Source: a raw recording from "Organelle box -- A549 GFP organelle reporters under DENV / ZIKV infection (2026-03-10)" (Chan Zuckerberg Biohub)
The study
Live A549 human lung adenocarcinoma cells, each well carrying one GFP-tagged organelle marker, were imaged in 3D every 6 h on a spinning-disk confocal in two uninfected wells, one dengue-infected well and one Zika-infected well per marker. The collection allows organelle reporters and label-free appearance to be compared across these conditions.

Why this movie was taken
It is one of 16 fields from the dengue well (C5) with GFP-tagged G3BP1, a marker for stress granules. Left panel: GFP, the archive's maximum projection, which may not span the full cell depth (gamma 0.7, fixed contrast, brightest parts can saturate). Right panel: the same field in label-free phase, one plane, reconstructed from brightfield. There are only 4 frames, at 0, 6, 12 and 18 h after the first; filming began a few hours after virus was added, exact delay and dose not given. Scale is 0.353 µm per pixel. No channel reports which cells are infected. Cells can move, divide or detach unseen between frames; bleaching, drift and focus are uncorrected. Fields of one well may overlap and are not independent replicates. The field was not chosen for what it shows.

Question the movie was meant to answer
Do the G3BP1 signal's distribution and brightness, and the cells' number and appearance in phase, change over 18 h in the dengue well, and if so in which cells and when?

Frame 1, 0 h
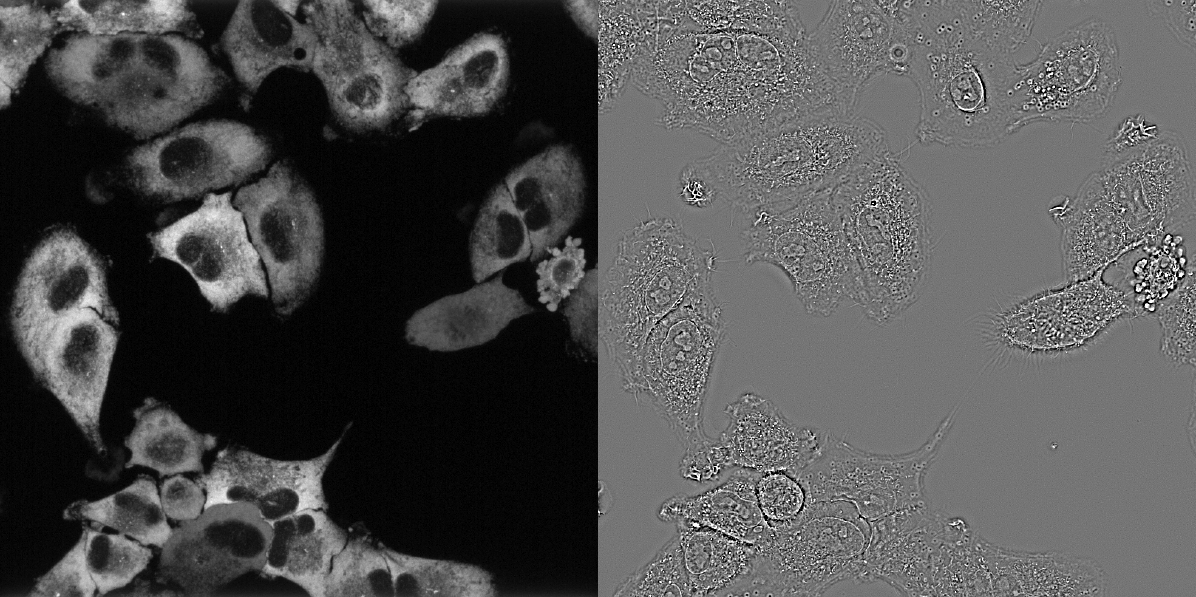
These A549 lung epithelial cells carry GFP-tagged G3BP1, an RNA-binding protein that normally stays dispersed in the cytosol. When stress stalls translation, typically through eIF2α phosphorylation, G3BP1 binds the released mRNA and condenses with it into stress granules. Dengue virus, whose RNA genome is translated and copied at ER membranes, can trigger this pathway through double-stranded RNA sensing by PKR. In other work, however, dengue often limits granule assembly, and its noncoding sfRNA binds G3BP1, dampening interferon-driven translation. The movie therefore tests whether G3BP1 condenses, stays dispersed or changes in amount as infection could progress.

At this point most cells look unstressed by this measure: G3BP1 fills the cytoplasm, is largely excluded from nuclei, and forms only sparse, tiny puncta in a few cells, too few and small to call stress granules. Brightness differs several-fold between neighbours, probably from unequal reporter expression. Most cells are spread and adherent in loose islands with open space to migrate into, and several have lobed or paired nuclei. One cell at the edge of an island is shrunken and covered in blebs, probably dying, while a small round cell in the lower cluster could be dividing or detaching. So early after virus addition, neither can be attributed to dengue.

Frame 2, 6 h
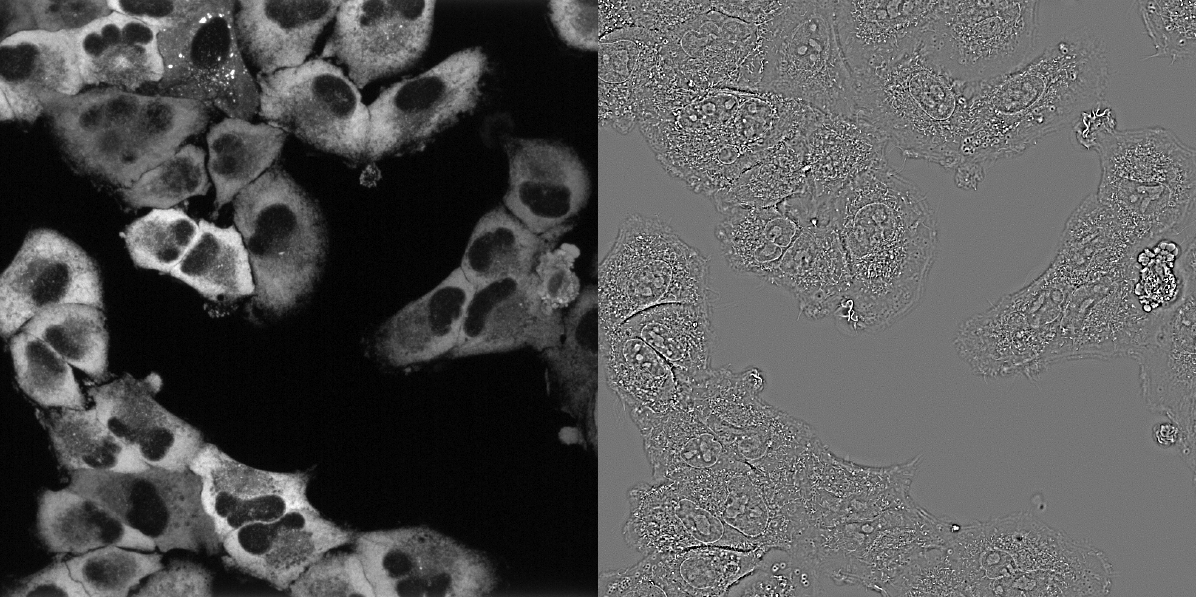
One cell at the upper edge now carries many bright G3BP1 puncta of mixed size, up to about 2 µm, mostly beside its nucleus, over a dim cytosol. This fits stress granules drawing G3BP1 out of the dispersed pool, probably after translation stalled. Dengue sensing through PKR could cause that, although in other A549 infections eIF2α phosphorylation rose only after 12 h [PMC10653888], so this cell would be early; another stress could do the same, and protein aggregates or lysosomal accumulation would look similar. The islands have shifted, so I cannot be sure which earlier cell this is or whether it was already dim. It remains flat and attached in phase, with no sign of dying.

Its neighbours keep G3BP1 dispersed, so any response is cell-specific. They are also still proliferating: the brightest cell in the central island has become two equally bright cells, most likely daughters sharing its reporter, and the elongated cell above it and one of the left-hand pair appear to have divided too. Any infection has therefore not stopped the cell cycle across the field. The blebbed cell stays shrunken and its G3BP1 has dimmed, supporting death.

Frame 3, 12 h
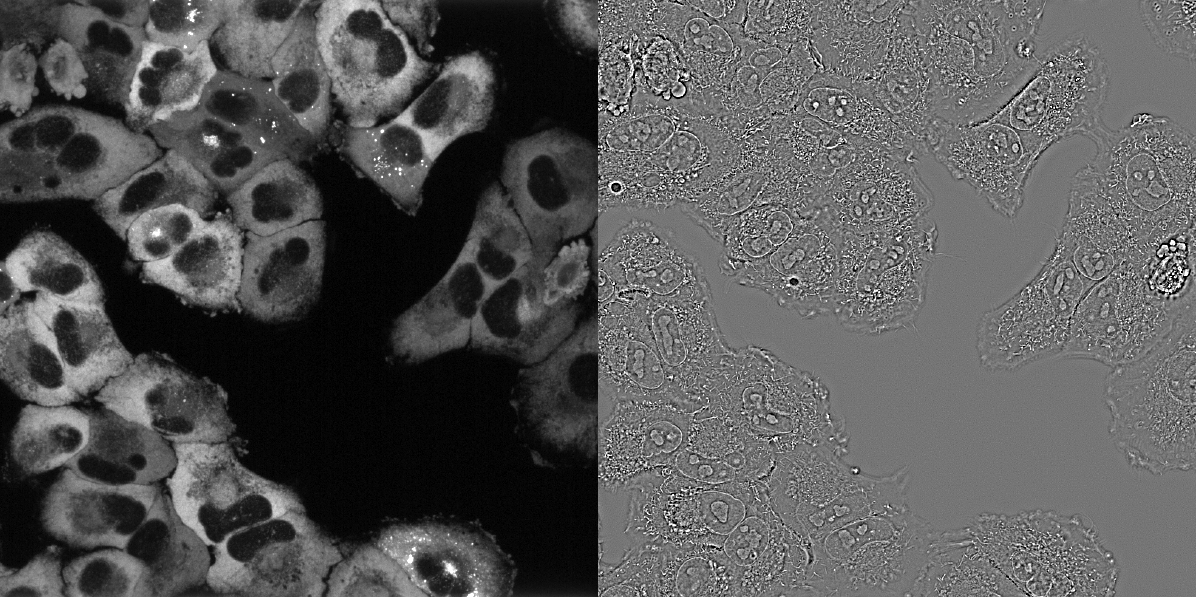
G3BP1 has now condensed in more cells: bright puncta or clumps mark at least six, against one obvious case at 6 h. The dim area in the upper island probably holds the earlier granular cell after migrating, so its puncta either persisted or re-formed. The bottom-edge cell, whose G3BP1 was mostly dispersed, now has coarse clusters beside its nucleus and fine puncta through its cytoplasm, and one of the two cells at the island tip in the upper right has scattered puncta. A cell in the right-hand island instead gathers a smooth, hazy patch of G3BP1 beside its nucleus.

In the bright sister pair, one cell has gained a compact juxtanuclear clump about 3 µm across while its equally bright sister has not, so reporter level alone does not explain condensation. Staggered, cell-by-cell onset could reflect dengue RNA accumulating and activating PKR. However, scattered puncta fit stress granules better than juxtanuclear clumps, which could be aggresomes or lysosomal material.

The granular cells remain spread and attached. Two shrunken, blebbing cells of equal size side by side at the upper left lack bright puncta. They may be dying, but newly separated daughters can bleb too, so they say little about whether condensation and death go together.

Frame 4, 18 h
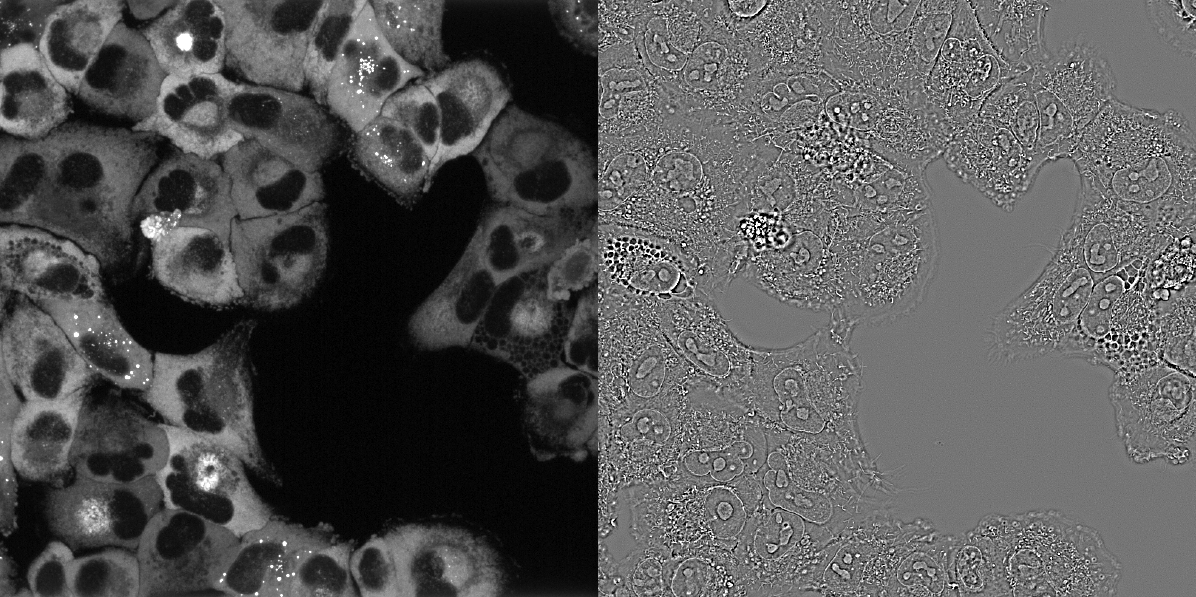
G3BP1 condensation has spread to about a dozen of some forty cells, in two distinct forms. An elongated cell on the left edge and others at the top and bottom carry discrete, scattered, round puncta, the pattern that best fits stress granules. The island-tip cell keeps its puncta, but the bottom-edge cell has lost most of its clusters and a dim upper-island cell nearly all its puncta, so condensates may dissolve in some cells. Four uninfected fields show only a small juxtanuclear dot in many cells, so scattered puncta belong to the dengue well.

In two lower-left neighbours, G3BP1 instead gathers in a juxtanuclear rosette or fine cluster, where at most a hazy zone lay at 12 h. In other work, G3BP1 joins Zika replication complexes [PMC6613768], so it may be collecting around dengue ones; a centrosomal aggresome could look similar. The rosette cell's indented nucleus is no evidence either way, being lobed since 0 h.

Damage is also appearing: two cells have filled with G3BP1-excluding vacuoles, possibly swollen ER or endosomes; the one in the right-hand island already had a juxtanuclear G3BP1 patch at 12 h. A shrunken, ragged, bright body sits where the clump-bearing sister was, suggesting that it died. A second coarse, granular mass, visible only in phase, overlies the upper island where dim granular cells had been. Most cells stay spread, G3BP1 dispersed. Without an infection marker, dengue inside these particular cells is unproven.

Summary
G3BP1 is normally dispersed in the cytosol. When translation stalls, it can condense with released mRNA into stress granules. Dengue RNA can trigger this through PKR, although the virus often suppresses assembly [PMC5225315].

At 0 h, these A549 cells held G3BP1 dispersed outside the nucleus, with no convincing granules. By 6 h, one still-spread cell had many bright puncta, while several neighbours had apparently divided. At 12 h, at least six cells had puncta or juxtanuclear clumps, and by 18 h about a dozen did. Some had scattered round puncta resembling stress granules; others had a juxtanuclear cluster, rosette or single compact clump up to 6 µm across. The bottom-edge cell lost most of its clusters and a dim upper-island cell nearly all its puncta, so condensates may be reversible, though migration makes identity uncertain.

One blebbed cell was probably dying from the start. By 18 h, two cells were filled with vacuoles, and a shrunken bright body sat where a clump-bearing cell had been. Most cells remained attached with G3BP1 dispersed, and the islands grew more crowded.

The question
Largely answered at the level of the well. G3BP1 distribution clearly changes: condensates are absent at 0 h, appear in one cell at 6 h, and mark more cells at 12 and 18 h, always a minority. A second field of the dengue well shows the same rise, while four fields from the two uninfected wells show almost no clustered puncta at any time, only a small juxtanuclear dot in many cells. Time in culture, imaging and reporter expression therefore do not explain the puncta. Cell number rises from roughly 30 to just over 40, with apparent divisions by 6 h and possible arrivals from outside the field; the area covered grows about 1.5-fold, near the low end of the uninfected fields. In phase, most cells look healthy; a pair of shrunken, blebbing cells appears at 12 h, and vacuolated cells and ragged remains at 18 h. Median G3BP1 brightness falls about 11%, much as in uninfected fields (9–11%), so there is no sign of a dengue-specific change in overall level. The movie cannot say whether the responding cells are the infected ones, and with one dengue well a well-to-well difference is not excluded. That requires an infection marker and more wells.

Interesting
At 18 h, two lower-left neighbours gather G3BP1 in a juxtanuclear cluster or rosette. G3BP1 colocalises with replication complexes in Zika-infected cells [PMC6613768], and flaviviruses concentrate ER into perinuclear compartments [PMC10754076], so this could be G3BP1 around dengue replication sites, or a centrosomal aggresome. The indented nucleus beside the rosette does not help, because it was lobed at 0 h and lobed nuclei are common in uninfected wells. The pattern is clear, its identity is not. Staining for NS3, double-stranded RNA, γ-tubulin and vimentin would separate them.

Two cells fill with vacuoles that exclude G3BP1, visible in both channels at 18 h; one had gathered G3BP1 beside its nucleus at 12 h, before the vacuoles were seen. They could be swollen ER, as in the paraptosis-like death reported for Zika [PMC6971992], or enlarged endosomes. No such cell was seen in the four uninfected fields. I am confident of the vacuolation, not its origin. ER and endosome markers with viral antigen staining would test it.

Two probable sisters, equally bright at 6 h, diverged: one formed a clump by 12 h and probably died by 18 h; the other stayed attached without bright condensates. Unequal viral load or stress signalling could explain this. Lineage certainty is moderate. Imaging every few minutes with a live infection reporter would test it.

